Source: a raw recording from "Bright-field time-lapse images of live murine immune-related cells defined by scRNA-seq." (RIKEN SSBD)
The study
The depositors filmed single live mouse cells, isolated each with an automated cell picker and assigned its type by single-cell RNA sequencing. One set covers three cell lines (T cell, leukemia, hematopoietic progenitor), the other primary blood CD4+ T, CD8+ T and B cells.

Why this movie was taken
It is one of many recordings pairing a cell's appearance over time with its sequenced type; it was not chosen for an event. The target is a hematopoietic progenitor line cell, imaged in a mixture of the three lines (inferred from the file name). No treatment or control is recorded; medium, temperature and substrate are unknown. Greyscale bright field, Nikon Ti2-E, 20x, one focal plane; brightness is optical contrast and depends on focus, not a reporter. 30 frames, 1 min apart, 0 to 29 min, none dropped or averaged. The field is 32 x 32 µm, enlarged 4x (0.08 µm per pixel as shown), with fixed contrast. The crop appears re-centred on the target each frame (inferred), so travel cannot be read and neighbours may shift. Any other cell in view is of unknown type.

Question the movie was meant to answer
What do the shape, outline and internal texture of this cell look like over 29 min, and do they change?

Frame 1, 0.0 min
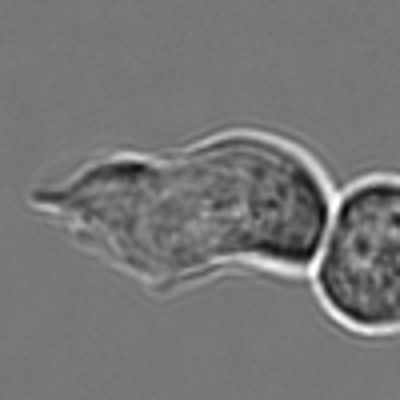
The view is centred on the long cell, so it is taken here as the target: a single cell of a hematopoietic progenitor line, a blood precursor. Other blood progenitors switch from spherical to polarized shapes when given migratory cues (PMC2794375). In such cells generally, branched actin pushes thin sheets of membrane outward, myosin II squeezes the cortex and pulls up the rear, and adhesions decide how much of that force grips the substrate. With no label or treatment, the recording asks how far this machinery reshapes an identified cell in half an hour.

At the start the cell is polarized and partly spread, about 24 µm long and 11 µm wide. Its body thins away from the neighbour into a low-contrast, angular sheet with a pointed tip and sharp corners, as expected where membrane is stretched between attachment points. The opposite end is thick and rounded, with a strong refractive edge, and presses against a rounder cell of unknown type; the flattened boundary shows close contact, though not whether they adhere or are recently divided sisters. Dark granules, probably vesicles or mitochondria, gather toward the thick end, and no nuclear outline is clear. The thin end is probably a lamellipodium, but one frame cannot tell an advancing front from a tail being stretched.

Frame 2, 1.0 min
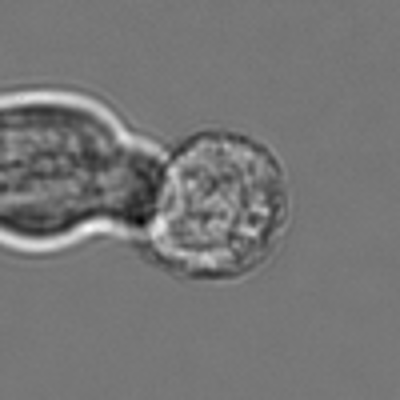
The two cells stay in contact, and the longer one has probably pushed or been drawn into a blunt neck at their junction. Its broad body, about 12 µm across, now narrows to about 7 µm before meeting the round cell, where it had ended in a smooth dome. Cortical tension squeezing cytoplasm into a protrusion, or adhesion pulling on that end, could produce such a neck within a minute. The thin far end is out of view, so whether it advanced remains open.

The central round cell, about 10 by 12 µm, is most likely the former neighbour after a jump in centring, not the spread cell rounding up, so which of the two is the target is now unsettled. The round cell has lost its strong refractive rim and shows sharper granules, while the long cell keeps its rim. Flattening or a change in height could explain this; it is not evidence of death.

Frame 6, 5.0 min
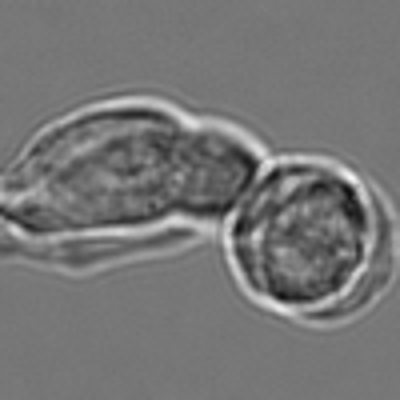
Both cells keep remodelling their edges while staying in contact, so the pair is alive and mechanically active; whether it travels cannot be read from a re-centred view. The long cell's neck first fills out into a smooth taper against the round cell by 3 to 4 min. By 5 min a shallow waist sets off a lobe about 7 µm wide at the contact. Cytoplasm squeezed toward the partner through a contractile ring of cortex could produce this, as could a fresh protrusion.

Between 4 and 5 min a thin, low-contrast sheet about 3 µm wide appears along the long cell's flank, and a narrower crescent appears on the round cell's free side. They are probably actin-driven lamellae, although their simultaneous appearance leaves a focus change or an underlying thin cell possible. The round cell had already shown an angular outline and a flap at 2 to 3 min, then rounded up again, so its protrusions are short-lived.

Its refractive rim returned by 2 min, so that loss was transient, probably height or focus. The centring now falls between the cells, leaving the target unsettled.

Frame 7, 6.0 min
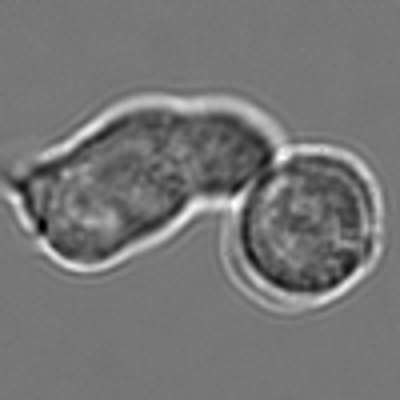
The long cell has folded its thin flank sheet back into a thicker body, so its edge is exploratory rather than a lasting front. Most of the sheet is gone, but the body now bulges where the sheet's outer corner was, which suggests cytoplasm partly filled it while the stretch nearer the contact withdrew. Its far end, a taper last minute, is now blunt with one short pointed tip, probably a remaining attachment resisting cortical contraction. Such rapid loss makes an underlying separate cell less likely.

The waist persists but has deepened only on the flank where the sheet was and has nearly smoothed out on the other. The cell is therefore bending there, which argues against the evenly tightening contractile ring suggested earlier.

The round cell's crescent is now on the side below the junction. Either one lamella withdrew as another formed, or its body shifted over a thin skirt. The pair remains in contact.

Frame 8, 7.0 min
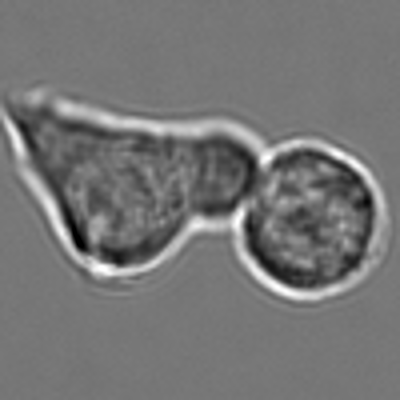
The long cell is stretching its far end again, so last minute's blunt shape was brief. A broad, angular taper now ends in a sharp tip, the end face has lengthened from roughly 4 to 12 µm, and the flank above it has gone from arched to nearly straight. Straight edges meeting at corners suggest cortex under tension between attachments. Either new actin-driven membrane pushed the tip out, or the old tip held while the body shifted around it; the tip lies at the field edge, so this is unresolved.

The contact lobe stays about 6 to 7 µm wide but is shorter, blunter and smoother than the granular body, so larger organelles may be excluded from it. It persists although the cell has straightened, so bending alone no longer explains the waist.

The round cell has lost its crescent below the junction, and only a faint one lies on its free side; a short-lived lamella or rocking over a thin skirt both still fit. Its coarser granules may reflect focus. The pair remains in contact.

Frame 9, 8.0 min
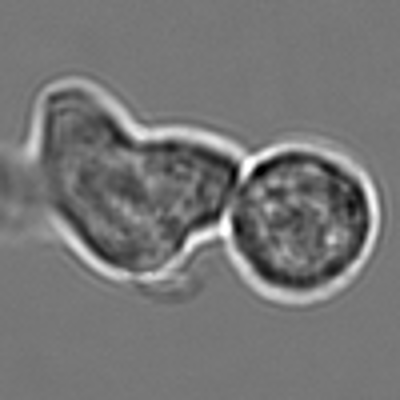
The long cell has let its pointed far end go: that end has drawn back about 3 µm relative to the round cell and become a blunt lobe about 6 µm wide. The nearly straight flank now has a deep notch behind the lobe. Release of an adhesion at the tip, followed by cortical recoil, would fit, while actin or cytoplasmic pressure probably pushes the lobe outward. The taper was therefore another brief extension, not a stable front.

A blurred patch beside this end interrupts its rim; it could be a protrusion raised out of focus or another cell. A faint flap has also appeared below the body, probably a new thin lamella.

Granular texture now reaches the contact, and the neck has become a taper with a step on one flank. This weakens the earlier suggestion that the contact lobe excludes organelles. The contact itself holds at about 5 µm despite the reshaping. The round cell loses its faint crescent and stays rounded, so remodelling is now mostly in its partner.

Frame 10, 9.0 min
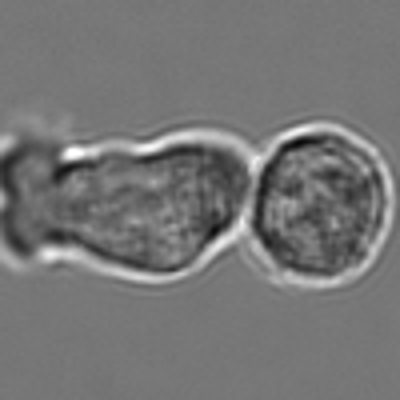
The long cell has straightened and reabsorbed the blunt lobe and notch of the last minute, so that lobe was another short-lived bulge. Cytoplasm has probably been pushed toward the partner: the stepped neck has filled into a broad, granular dome, while the body narrows to about 6 µm at the other end. Contraction there would drive this flow, though rotation could contribute. The faint flap below has gone.

Beyond the narrowing, a smooth, granule-poor region flares to about 9 µm, where the blurred patch lay. No boundary separates it from the body, which favours a protrusion of this cell, probably a lamella or hyaline lobe now nearer focus; an overlapping cell remains possible.

The round cell has turned from smooth to faceted, with a thin crescent beside the junction, so its edge is remodelling again. The pair still touches over about 5 µm, but a continuous pale line now separates them; the contact may be loosening, or its tilt or focus has changed.

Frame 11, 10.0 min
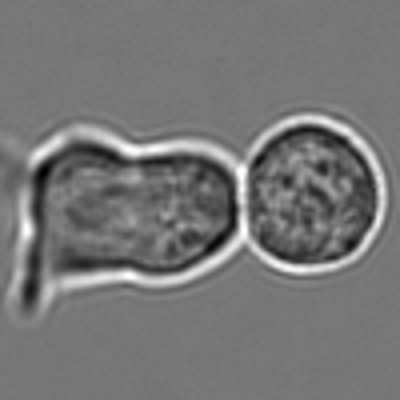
The long cell has filled its smooth, flared end with cytoplasm and squared off, reversing the last minute's push toward its partner. The constriction behind the flare has opened: that part of the cell, about 8 µm between its rims a minute ago, is now about 11–12 µm wide, and granular texture reaches nearly to the far end under one continuous rim. This supports the flare being this cell's own protrusion. A shallow waist lies nearer the partner, about 9 µm from the contact, where the cell is still about 10 µm wide, so it is not the old constriction relaxed. The cell is also at least 2–3 µm shorter, so relaxation at the constriction and shortening of the body probably moved cytoplasm into the flare.

A narrow spike, about 2–3 µm long, now projects from one corner of the straight end face; it is probably a retraction fibre left as membrane pulled back, although a new protrusion is possible. A faint blur outside the completed rim may be another cell or an out-of-focus process.

The round cell has lost its facets and crescent, consistent with even cortical tension. The contact has straightened and remains about 5 µm long, so the pale line earlier read as possible loosening has not led to separation.

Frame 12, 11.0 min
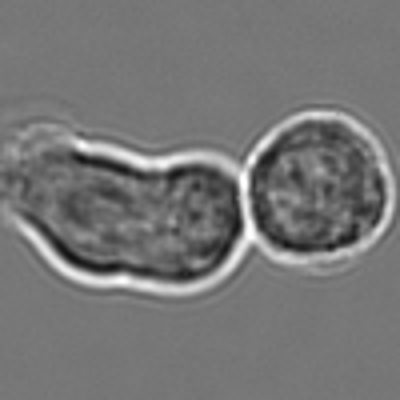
The long cell is pushing out its far end again, so the squared face of the last minute was only a pause. The straight end rim and corner spike have gone. Mottled cytoplasm now continues without a visible boundary into a faint, rimless lobe that reaches the field edge, at least 2 µm farther from the contact. The adjoining flank curves smoothly where the spike's corner was. Release or reabsorption of the spike, with actin or cytoplasmic pressure driving a thinner protrusion, would fit. The lobe lies where the faint blur was, which favours that blur being this cell's own out-of-focus process, although an overlapping cell is not excluded.

The shallow waist remains about 10 µm wide, and the end nearer the partner has rounded into a dome, so the expansion has not visibly drained it. The round cell is slightly faceted again, with a faint crescent on the side below the junction, probably another brief edge fluctuation or a focus change. The contact still spans about 5 µm, holding while both cells change shape.

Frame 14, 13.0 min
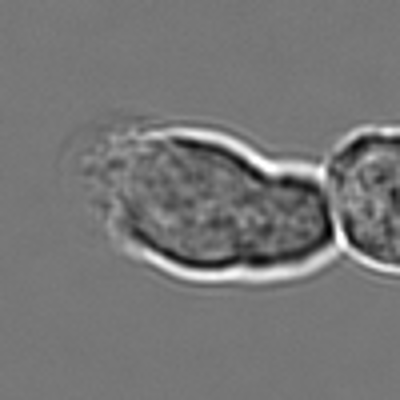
The long cell has widened its far protrusion into a broad, ragged front and drawn in the end next to its partner, the clearest sign yet of front-rear polarity. At 12 min the lobe was confined to one corner, about 5 µm wide, while the rest of that end was rounded and rimmed. By 13 min a frayed fringe spans nearly the whole end, about 9 µm across. It is probably an actin-driven ruffling lamellipodium with short spikes; blebbing or retraction remain possible.

Meanwhile the contact lobe slims from roughly 11 to 8 µm, and the waist on one flank moves from about 7 to 5 µm from the junction. Cytoplasm passing through a constriction toward the front would fit, as crawling leukocytes do, although total length stays near 20 µm, so net advance is unproven.

The contact holds at 5–6 µm, but its pale line has faded along one half, perhaps from tilt. Centring now falls on the long cell, favouring it as the target after all, though not proving it.

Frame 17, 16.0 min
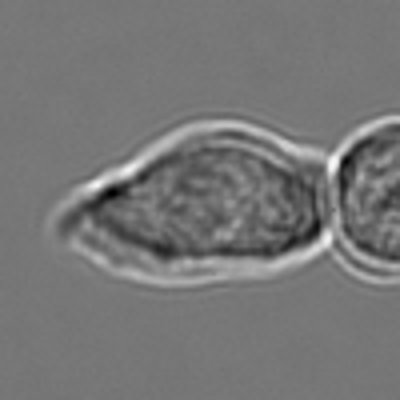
The long cell keeps protruding from its free end but cannot hold one front there, so its axis of polarity outlasts any single protrusion. By 14 min the ragged fringe gives way to an angular, indented edge with a blurred finger about 6 µm long, probably raised out of focus. By 15 min the finger is gone and that edge has rounded up, although overall length barely changes, at about 21–22 µm; by 16 min it tapers to a point at about 22–23 µm. Alternating local actin-driven extension and cortical contraction would fit. The broad front at 13 min was therefore transient.

The waist sharpens at 15 min, then mostly fills by 16 min, so cytoplasm has probably shifted through a relaxing constriction. A smooth margin about 2 µm wide follows the lower flank from 15 min. A thin lamella is possible, but it copies the body's contour, and doubled rims also run along the upper flank and the round cell, so it is probably largely optical.

The round cell swings around the junction and back while contact holds at 5–6 µm, which favours adhesion over chance touching.

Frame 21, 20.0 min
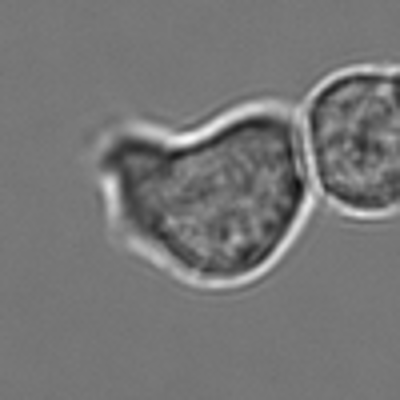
The long cell runs through another protrusion cycle at its free end, and collapse is the fast phase. By 17 min the point has drawn in to a frayed edge and the cell has shortened from about 22–23 to 18–19 µm. It then stretches to about 22 µm by 19 min, with a thin, ragged wedge and a dark spike about 3 µm long. Within the next minute it shortens to about 17 µm, leaving a blunt, granule-poor hook behind a dent. Actin probably drives the slower extension; adhesion release with myosin-driven cortical contraction would explain the recoil.

The body bulk also shifts: the neck beside the partner at 17 min fills in by 19 min while the free end thins, so cytoplasm probably flowed toward the contact.

Doubled rims keep coming and going on both cells, which supports an optical origin for the earlier margin.

The round cell becomes faceted, then smoother. Contact holds at about 6–7 µm; its paired pale lines need not mean separation.

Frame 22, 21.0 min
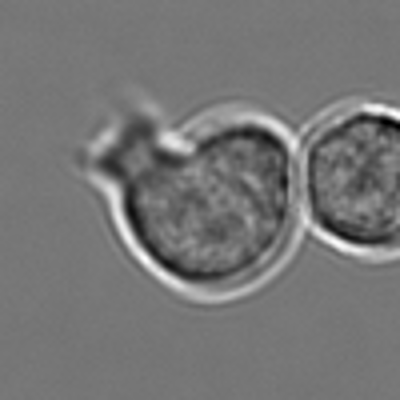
The long cell is rounding up its main body while its free end keeps a small, active protrusion, so the recoil of the last minute has not ended its protrusive activity. The body, lopsided at 20 min, is now nearly circular, about 12–13 µm across inside its rim, which suggests that cortical tension has evened out around most of the cell. The blunt hook has become a granule-poor stub about 4–5 µm wide, set off by a sharper notch and branching into blurred, finger-like tips. Actin-driven ruffling lifted off the substrate is most likely, although membrane folded up by retraction could look similar. Overall length stays near 17 µm, so the stub has been reshaped more than extended.

The round cell moves about 3 µm around its partner and becomes faceted again. The stub turns the same way by a similar angle, roughly 10–15°, so the joined pair is probably rotating as a unit. Contact still spans about 6 µm, with a wider pale band between the two dark edges. Thin margins appear on both cells at once, so tilt or focus probably contributes, and the band is not evidence of separation.

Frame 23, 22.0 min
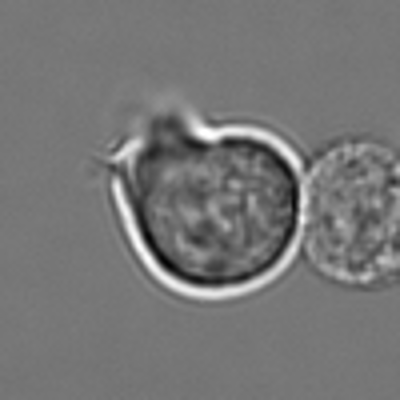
The long cell is drawing its free-end protrusion back toward the body, but not evenly. The branched stub has shortened into a blurred, dark lobe about 3–4 µm wide, while one corner stays out as a sharp spike joined to the body by a thin web. Cortical contraction pulling most of the stub in around a remaining attachment would fit, though the blur suggests the lobe is partly raised off the substrate. The main body stays nearly circular, about 12 µm inside its rim, so cortical tension still rounds it.

The round cell loses its strong rim and facets and shows sharp granules across about 11 µm, as one cell did at 1 min. Its partner keeps a strong rim, so the two probably now sit at different heights; flattening or damage could also weaken its rim, and this frame cannot establish death. It has also moved about 3 µm farther around its partner in the same direction as a minute ago, still in contact, so the turn of the pair is continuing rather than reversing. Doubled rims vanish from both cells together, supporting an optical origin.

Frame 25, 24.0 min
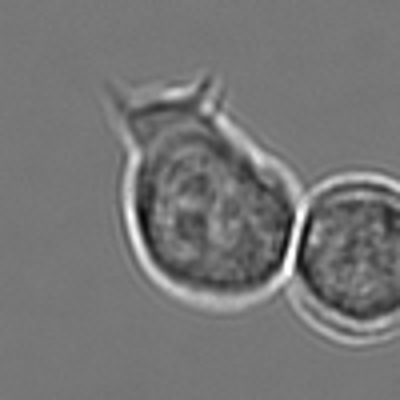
The long cell is rebuilding a front at its free end, so the withdrawal at 22 min was only a pause. The corner spike and its web are gone by 23 min, and the dark lobe has become a blurred, frayed column about 4–5 µm long. By 24 min this end is a sharper, granule-poor trapezoid about 6 µm wide, with two diverging spikes 2–3 µm long and a slightly concave edge between them. Actin probably supports the spikes while membrane tension draws the edge inward; the protrusion may also have settled closer to the focal plane. The nearly circular body has lengthened toward it, as expected if cortical tension has relaxed there or cytoplasm is flowing in. Two dark patches persist behind faint arcs, possibly nucleoli in a nucleus, but unproven.

The round cell regains its strong rim by 23 min, so its pale phase was reversible, which argues against lasting damage. It swings around the junction again while the straight contact holds near 6 µm.

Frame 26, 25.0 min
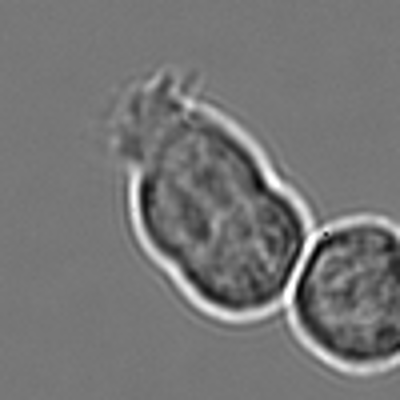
The long cell turns its two-spiked trapezoid into a broad ruffling front and squeezes its body behind it, returning to the polarized form of 13 min. The concave edge and paired spikes give way to a frayed, granule-poor fringe about 8 µm wide with several short fingers, probably renewed actin assembly along the end rather than tension between two attachments. Part of the fringe is blurred, so ruffles may be lifting off the substrate.

The body loses its rounded outline. A shallow waist about 8–9 µm wide inside the rim now indents both flanks, roughly 7 µm from the contact. Paired indentations fit a contractile cortical band better than bending, and such a band could push cytoplasm toward the front. Early division is possible but less likely given the active front and earlier transient waists.

The round cell shifts slightly around the junction, loses its doubled rim again, probably through tilt or focus, and keeps a straight contact near 6 µm.

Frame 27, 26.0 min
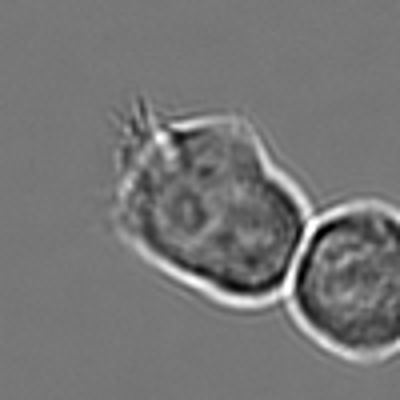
The long cell collapses its broad ruffling front within a minute and spreads sideways, so the polarized form was again brief. The 8 µm fringe shrinks to a tuft of fine, sharp spikes 2–3 µm long at one corner, with a narrow, uneven margin along the rest of that end. The spikes reach no farther out than the old ruffles did while the body edge has drawn back, so they are probably retraction fibres or the actin bundles of the folded ruffle; new filopodia are possible.

The body becomes shorter and about 2 µm broader. A blunt shoulder now stands out on the flank beside the front, its corner low in contrast, probably a thin new protrusion or a bulge of displaced cytoplasm.

The waist stays sharp below this shoulder but nearly smooths out on the other flank. This weakens the paired contractile band proposed at 25 min and makes early division still less likely.

The two dark patches persist through the reshaping, as a nucleus would, but remain unproven. The round cell stays smooth, and the straight contact holds near 6 µm.

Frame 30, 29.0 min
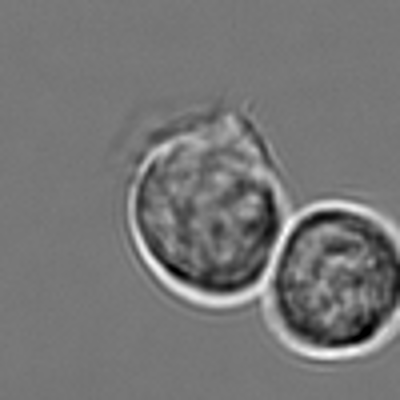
The long cell abandons its far-end front, rounds up, and starts protruding from a different part of its edge. By 27 min it has reabsorbed the shoulder and lost its waist on both flanks, which argues further against division; only two spikes, about 3 µm long, remain. Within the next minute they give way to a frayed margin shifted toward one flank. By 29 min the body is nearly round, about 11–12 µm inside its rim, with a granule-poor pointed corner on that flank and a blurred veil beside it. It has shortened from about 17 to 14 µm since 27 min, and its outlined area has dropped by about a quarter since 25 min, as expected when a spread cell contracts and becomes taller.

The partner's position barely turns between 26 and 29 min, while the protruding site moves roughly 50–60° toward it. The pair is therefore no longer turning together. Actin assembly moving around the cortex would fit, as would the long cell rolling against its partner; the two dark patches can no longer be followed, so their nuclear reading remains unsupported. The axis that had pointed away from the contact is thus not fixed.

Doubled rims at 28 min affect both cells, so are probably tilt or focus. The contact holds near 6 µm: over 29 min the pair never separates, while the long cell repeatedly extends and collapses short-lived fronts. Which cell is the target remains unproven.

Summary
The long cell repeatedly extends and collapses protrusions while holding on to a rounder partner. Probably branched actin pushes its edge out, adhesions briefly anchor it, and myosin-driven cortical tension pulls it back; no label tests this. At 0 min it is stretched to about 24 µm, with a thin angular end facing away from the partner. It folds in a flank sheet by 6 min, stretches a taper at 7 min and loses it by 8 min. A broad ragged front with a waist behind it forms at 13 min and returns briefly at 25 min. Extension to about 22 µm by 19 min ends in shortening to about 17 µm by 20 min. From 21 min the body is mostly rounder. Between 20 and 25 min the partner's position turns steadily by about 45° around the long cell, and the protruding end turns the same way, though less, so part of this is probably the pair rotating together. By 29 min the long cell is nearly circular and only about 14 µm long, its outlined area down by about a quarter from 25 min, with a protrusion shifted toward one flank. The round cell changes less, becoming faceted, shifting around the junction and losing its rim reversibly. The pair stays in contact in every frame, usually over 5–7 µm.

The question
The movie answers partly. If the target is the long cell, its shape and outline clearly change: elongated and angular at 0 min, tapered at 7 min, ragged-fronted at 13 min, round with a stub at 22 min and nearly round at 29 min. Most of its edge keeps a refractive rim, while active ends become thin, frayed or spiky. Its interior stays granular, but granule positions, rim strength and doubled edges vary with height and focus, so texture change is uncertain and no nucleus is proven. If the target is the round cell, the change is modest. Identity stays open because the two clues conflict. The view is centred on the long cell at 0 min and from 13 min on, on the round cell from 1 to 4 min, and on the pair in between. But in three other movies of this line, single cells stay rounded with short protrusions and outlined areas averaging 125–134 µm²; the round cell, at about 140 µm², resembles them, whereas the long cell covers about 175–250 µm². The long cell could be a larger progenitor, for instance late in its cell cycle, or belong to another line in the mixture.

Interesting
1. The pair stays joined while the long cell reshapes and both cells shift around each other. This could mean adhesion or recent sister cells, though their unequal sizes weigh against equal sisters. Persistent contact is certain; its cause is unknown. Gentle flow would test attachment, earlier filming would test kinship, and sequencing both would establish their types.

2. The long cell's largest measured collapse, about 5 µm between 19 and 20 min, outpaces the extension before it, about 3–4 µm over two minutes. It also shortens by about 4 µm between 16 and 17 min. This suggests adhesion release with cortical recoil. The shape change is clear, the mechanism a guess. Faster imaging with actin and adhesion reporters, with and without a myosin inhibitor, would test it.

3. The long cell's protrusions mostly form away from the contact, then shift toward one flank after 27 min while the partner stays put. The contact may sit at a rear pole like the uropod of T cells, which is enriched in adhesion receptors and where Rho activity drives contraction and suppresses protrusion (PMC3619129). The contact itself may instead suppress protrusion locally, and the late shift may be the cell rolling. Confidence is low from one pair. Comparing isolated and paired cells, or imaging a uropod marker with actin and an internal landmark, would distinguish these.

